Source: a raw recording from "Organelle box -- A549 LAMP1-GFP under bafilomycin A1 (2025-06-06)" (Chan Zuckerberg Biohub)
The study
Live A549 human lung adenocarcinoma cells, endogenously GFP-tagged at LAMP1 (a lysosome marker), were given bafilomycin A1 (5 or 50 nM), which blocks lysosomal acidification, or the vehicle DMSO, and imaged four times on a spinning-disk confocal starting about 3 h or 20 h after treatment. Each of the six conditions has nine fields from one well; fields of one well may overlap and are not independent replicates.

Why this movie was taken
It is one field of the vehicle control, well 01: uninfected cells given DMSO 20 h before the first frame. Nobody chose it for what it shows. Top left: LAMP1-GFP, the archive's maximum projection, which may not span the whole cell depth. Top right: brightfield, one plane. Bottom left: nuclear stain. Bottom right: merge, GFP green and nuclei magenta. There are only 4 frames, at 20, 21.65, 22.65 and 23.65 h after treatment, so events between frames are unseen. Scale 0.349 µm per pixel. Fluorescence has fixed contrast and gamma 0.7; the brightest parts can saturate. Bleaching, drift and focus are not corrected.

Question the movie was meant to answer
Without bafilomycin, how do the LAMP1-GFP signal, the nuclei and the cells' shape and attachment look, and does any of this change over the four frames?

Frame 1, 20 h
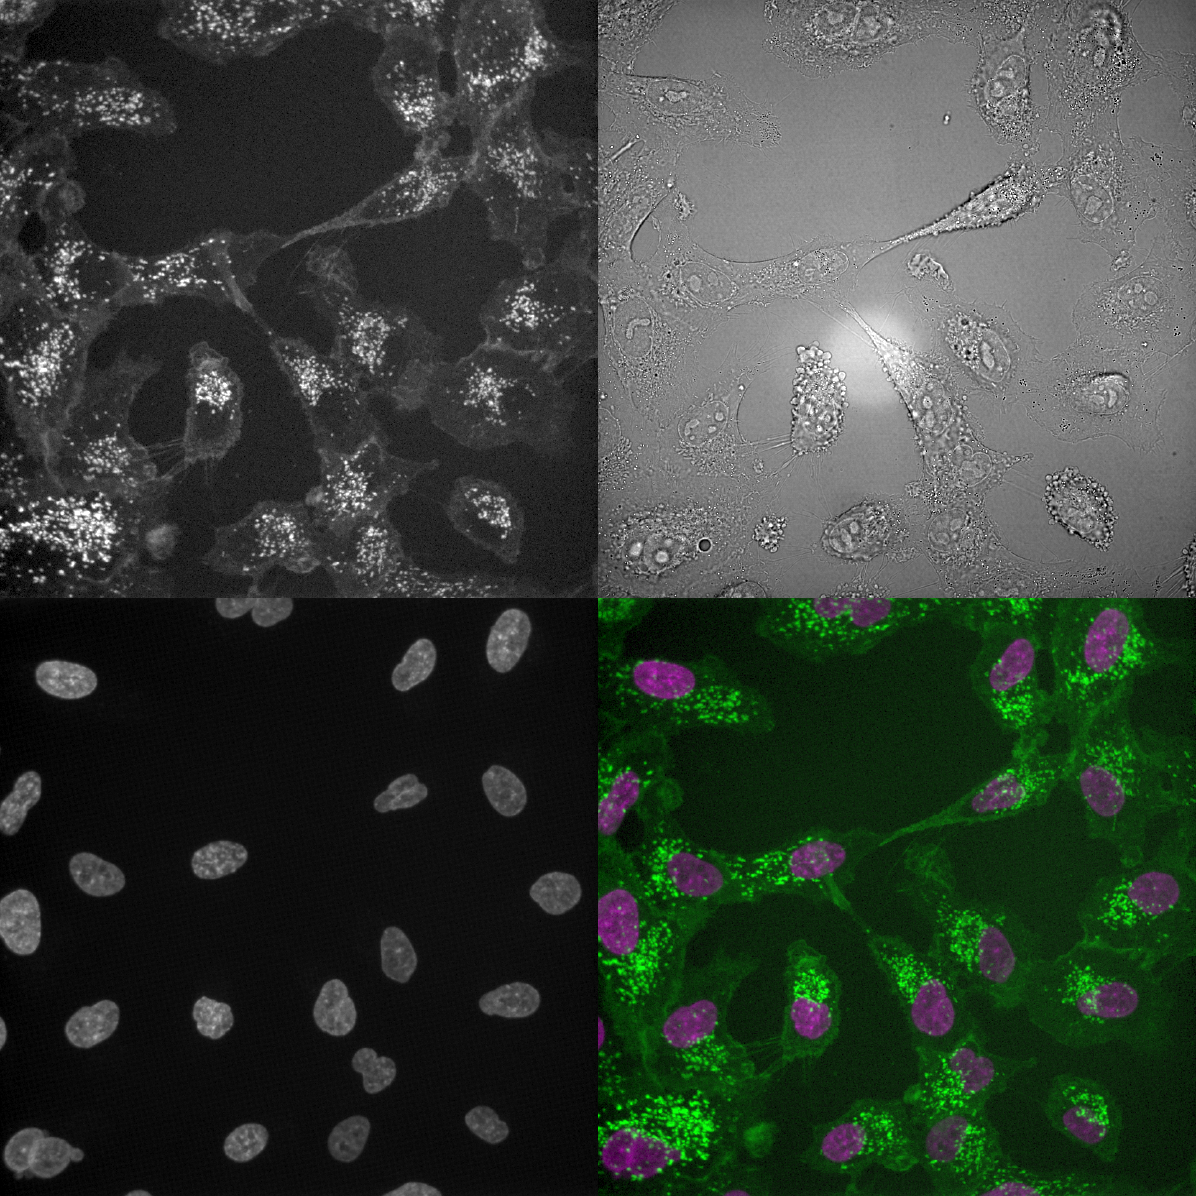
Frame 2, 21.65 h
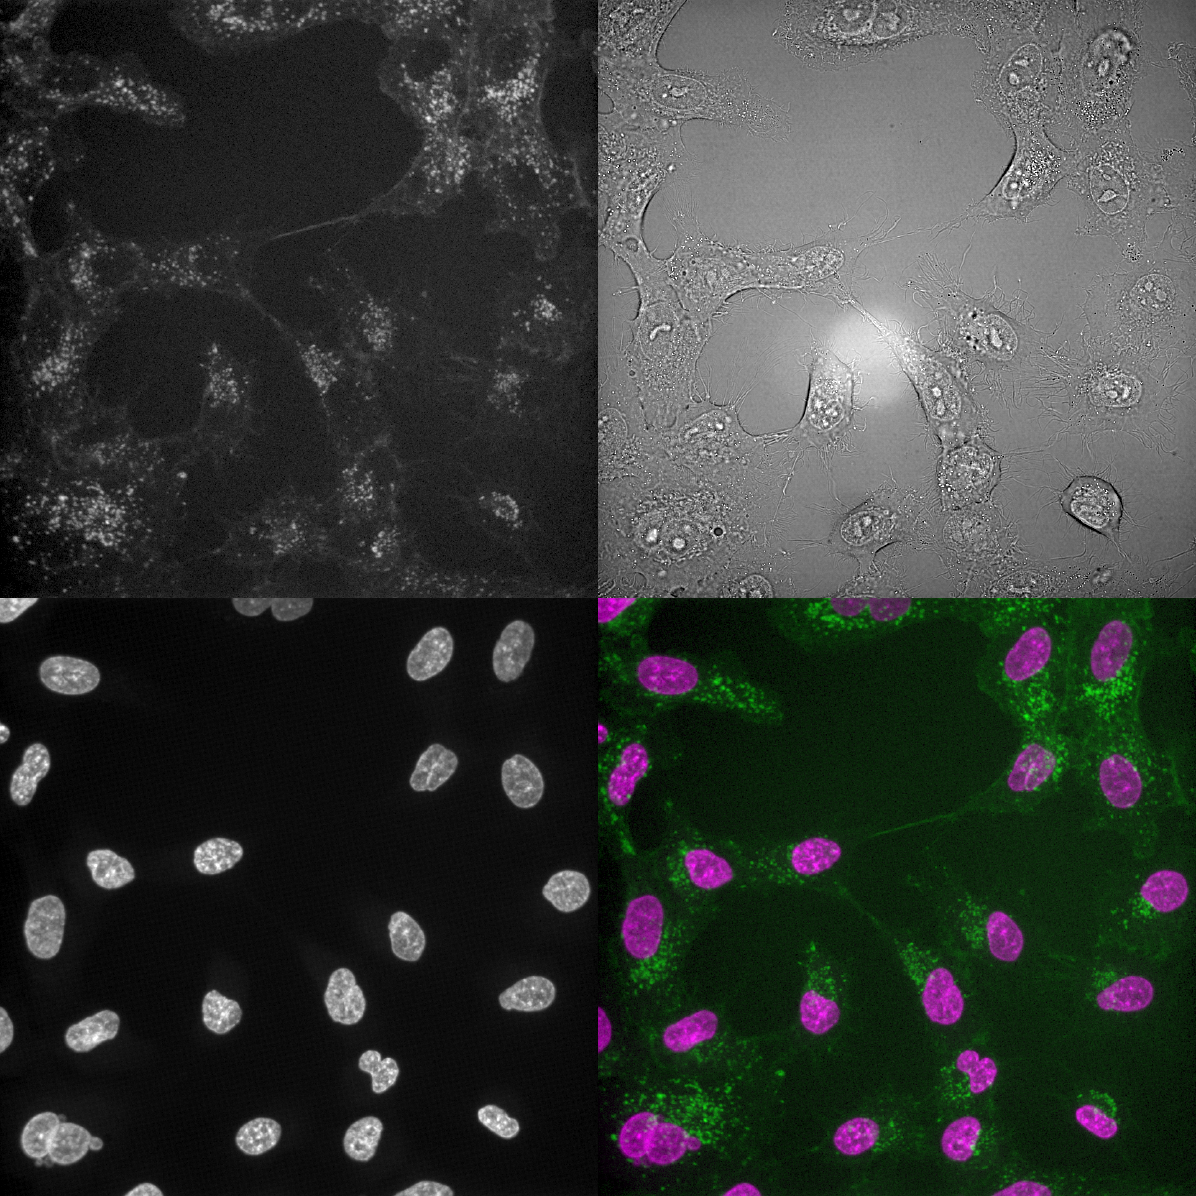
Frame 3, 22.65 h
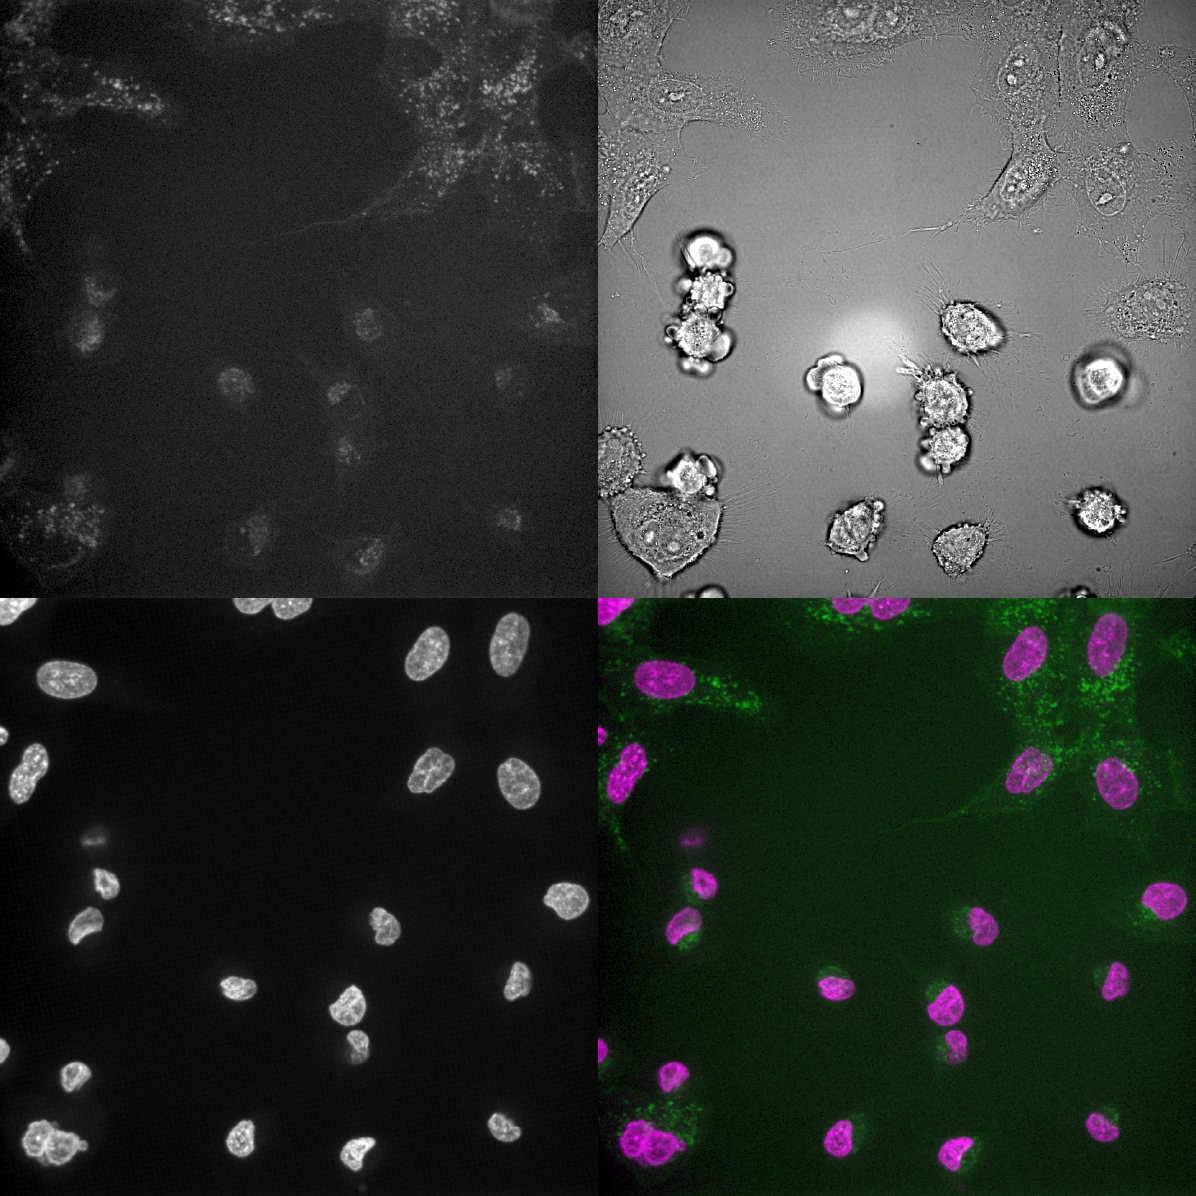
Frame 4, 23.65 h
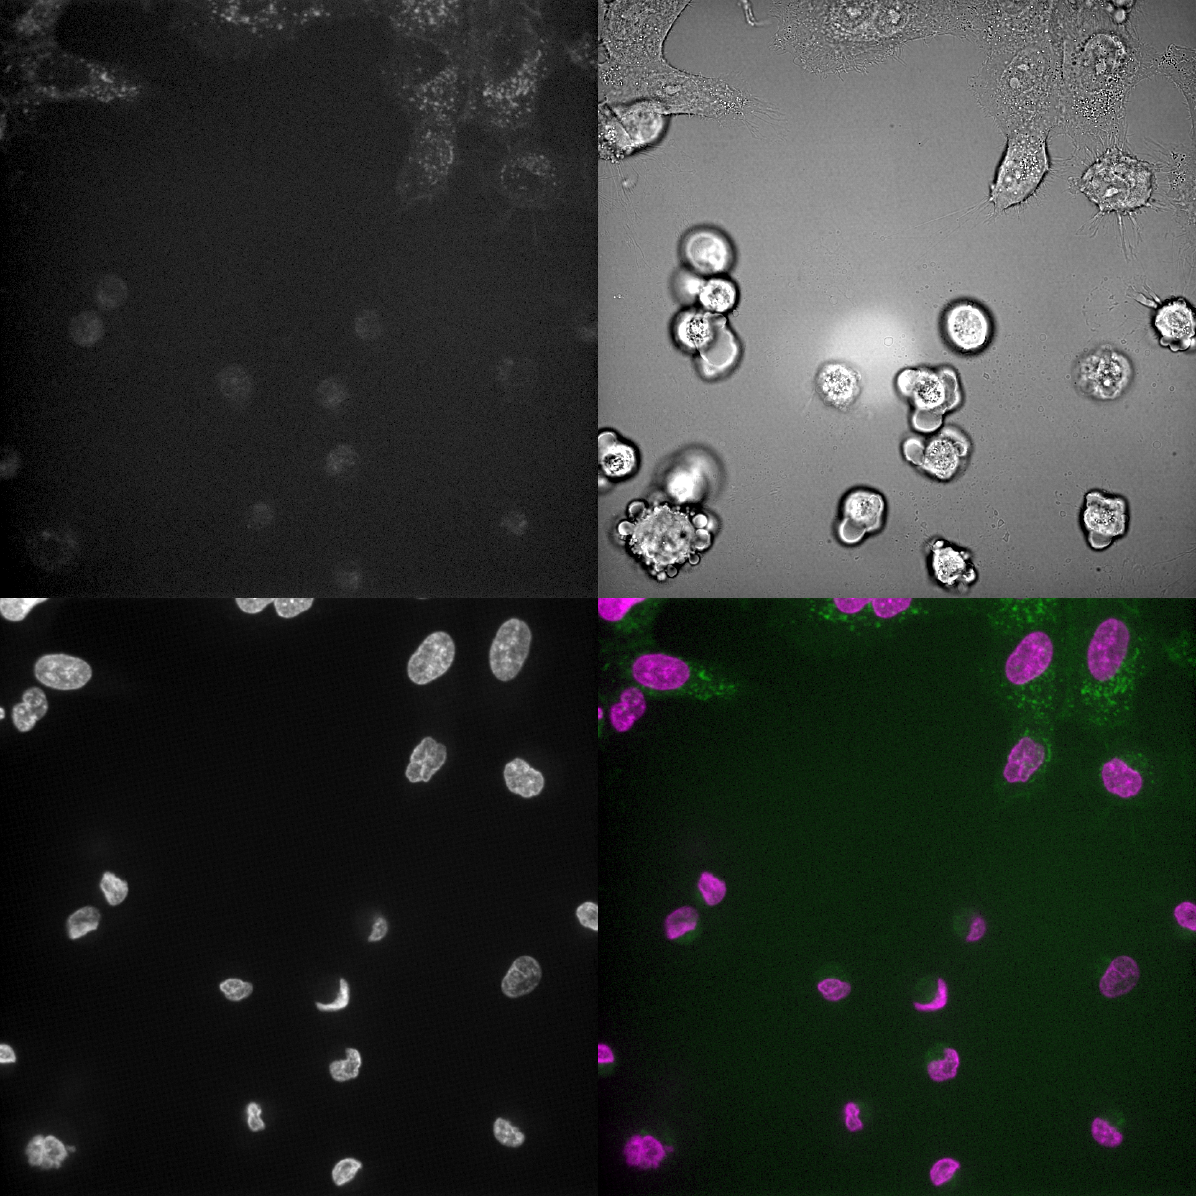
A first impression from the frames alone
Vehicle cells round up together, in a region that follows overlap with neighbouring fields. Frames: at 21.65 h most lower cells are still attached, though retracted. By 22.65 h nearly all have rounded, many with blebs and retraction fibres, while cells along the top stay flat. Earlier notes: the rounded region nearly matches the area that neighbouring imaged fields also cover, and cells outside the known overlaps in one of those fields were still flat. Inference: accumulated light dose, perhaps sensitized by the nuclear dye, crosses a threshold that shifts the balance from adhesion to contraction. This would confound any late phenotype in the bafilomycin wells. The match is not exact, because some cells beyond the overlaps retract by 23.65 h, which fits a lower dose acting later.

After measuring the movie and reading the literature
Vehicle cells round up mainly where fields overlap
In one well of control cells, 11 of 18 cells lying under two or three overlapping camera fields had rounded up by the third frame against 7 of 28 seen by one opened field, which suggests light damage from repeated imaging but does not prove it.

What cannot be tested comes first. There is no unlit or brightfield-only control, no stage log, and only three of nine fields of this well were opened. Light as the cause is therefore inferred, and the one dose-response test possible in other wells came out against a simple dose rule.

What is seen is clear. Vehicle-treated A549 cells are mostly attached at 21.65 h; by 22.65 h 13 of 20 nuclei in the main field belong to rounded cells, against 1 of 20 an hour earlier. Cells bleb, nuclei shrink, and cells along the top stay flat. This shows in single-plane brightfield, so projection or display scaling cannot have produced it.

Two neighbouring fields view the same cells, and the rounded patch starts near their shared upper edge. Among 46 unique cells, 11/18 covered by two or three of these fields had rounded by frame 3, against 7/28 covered once (p=0.029). In cells tracked without a large jump the contrast weakens to 6/13 vs 4/23 (p=0.12). Unseen fields may also have lit some once-covered cells.

GFP fell faster with more coverage, before most rounding: puncta contrast kept was 57, 42 and 33%, mean GFP 74, 64 and 57%. Puncta loss marks the next cells to round: 11/12 below 40%, 0/8 above 65% (AUC 0.94). But mean GFP gives only 0.70, so the puncta measure may include lysosome dispersal in stressed cells as well as bleaching. Retention is lower past two field edges, but the profile is noisy and a strip outside 001001 also falls.

In three fields of two other wells, rounding is rare: 2/58 at frame 3 and 10/61 at frame 4. Their early loss is milder, as light damage predicts. Yet at a matched lag, only 1/11 cells with 40-50% kept went on to round, against 6/13 here, and GFP kept did not predict rounding (AUC 0.49). Treatment, timing and dose rate differ, so this narrows the claim to this well.

Light damage remains the best reading, about 75% (inference). A local non-light insult is the main rival. Dye sensitization and an adhesion-to-contraction switch are untested.

Dose-dependent damage in illuminated cells is established (PMC4611486; PMC12738901). What is left as new is one unplanned instance in a vehicle control. The practical point is that late frames of these three fields should not serve as an undisturbed baseline.

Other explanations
1. Local non-light insult (medium, drying, debris) coinciding with the overlap: about 15%. For: one well, position predicts rounding (x AUC 0.78), and no dose response in other wells. Against: GFP loss rises with coverage, and the puncta association survives a smooth spatial trend.
2. Puncta contrast falls because already stressed cells disperse or lose lysosomes, so it is not a pure record of light: about 8% as the whole explanation, and likely as a part. For: puncta predict far better than mean GFP (0.94 vs 0.70). Against: mean GFP also falls with coverage.
3. Nuclear dye toxicity without light: about 1%; would not follow field overlap.
4. Focus, drift, projection or mitosis as the cause of the rounded look: under 1%; brightfield is a single plane, shows blebs and retraction fibres in independent scans, and neighbours round together.

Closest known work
Nearest opened: PMC4611486 (passages). Adherent U2OS, COS-7 and HeLa cells irradiated in a defined field die depending on dose and wavelength, most readily at 405 nm; labelling raises sensitivity. Same: damage confined to illuminated area and growing with dose. Differs: deliberate, strong exposure. Left as new here: only that unplanned field overlap may do this in an archived vehicle control (11/18 vs 7/28 cells, one well).
PMC12738901 PhotoFiTT (passages): dose-dependent phototoxicity in CHO and HeLa; separates stress rounding from mitotic rounding; notes photobleaching has been used as a proxy. Differs: deliberate doses, mitotic timing.
PMC11468280 (passages): Hoechst live imaging; recommends 4x or lower because phototoxicity cannot be excluded with high-resolution objectives. Differs: no overlap.
PMC8718804 and PMC11567556 (abstract openings only): light changes PC3 motility; damage in organoids at low and high light.
No report on rounding at field overlaps found in a limited search.

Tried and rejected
GFP loss as a common dose threshold: failed in the other wells at matched lag (AUC 0.49 by brightfield).
GFP puncta as a clean dosimeter: rejected; mean GFP gives AUC 0.70 and the 90th percentile 0.69. I measured the puncta version first.
Nuclear-stain brightening as a dosimeter: rho 0.14 with coverage.
Lattice extrapolation to unseen fields: not verifiable.
Exposure order from same-frame GFP: the ratio 0.76-0.79 (001001/main) is constant over frames, so vignetting is not separable.
Automatic edge changepoint: noisy. Local density (AUC 0.53) and starting GFP (0.45): no prediction.
Image processing: GFP is an archive projection that may miss depth, resized, gamma-encoded and 8-bit; cells thickening could lose puncta from it. Saturation (at most 0.9% of pixels near a cell) and black clipping (medians at most 0.1%) are too small to explain the loss. None of this can produce the brightfield rounding.
Folders other2 and other8 were decoded in the sandbox without my opening them; seen in checks, identity uncertain, excluded from all counts and conclusions.

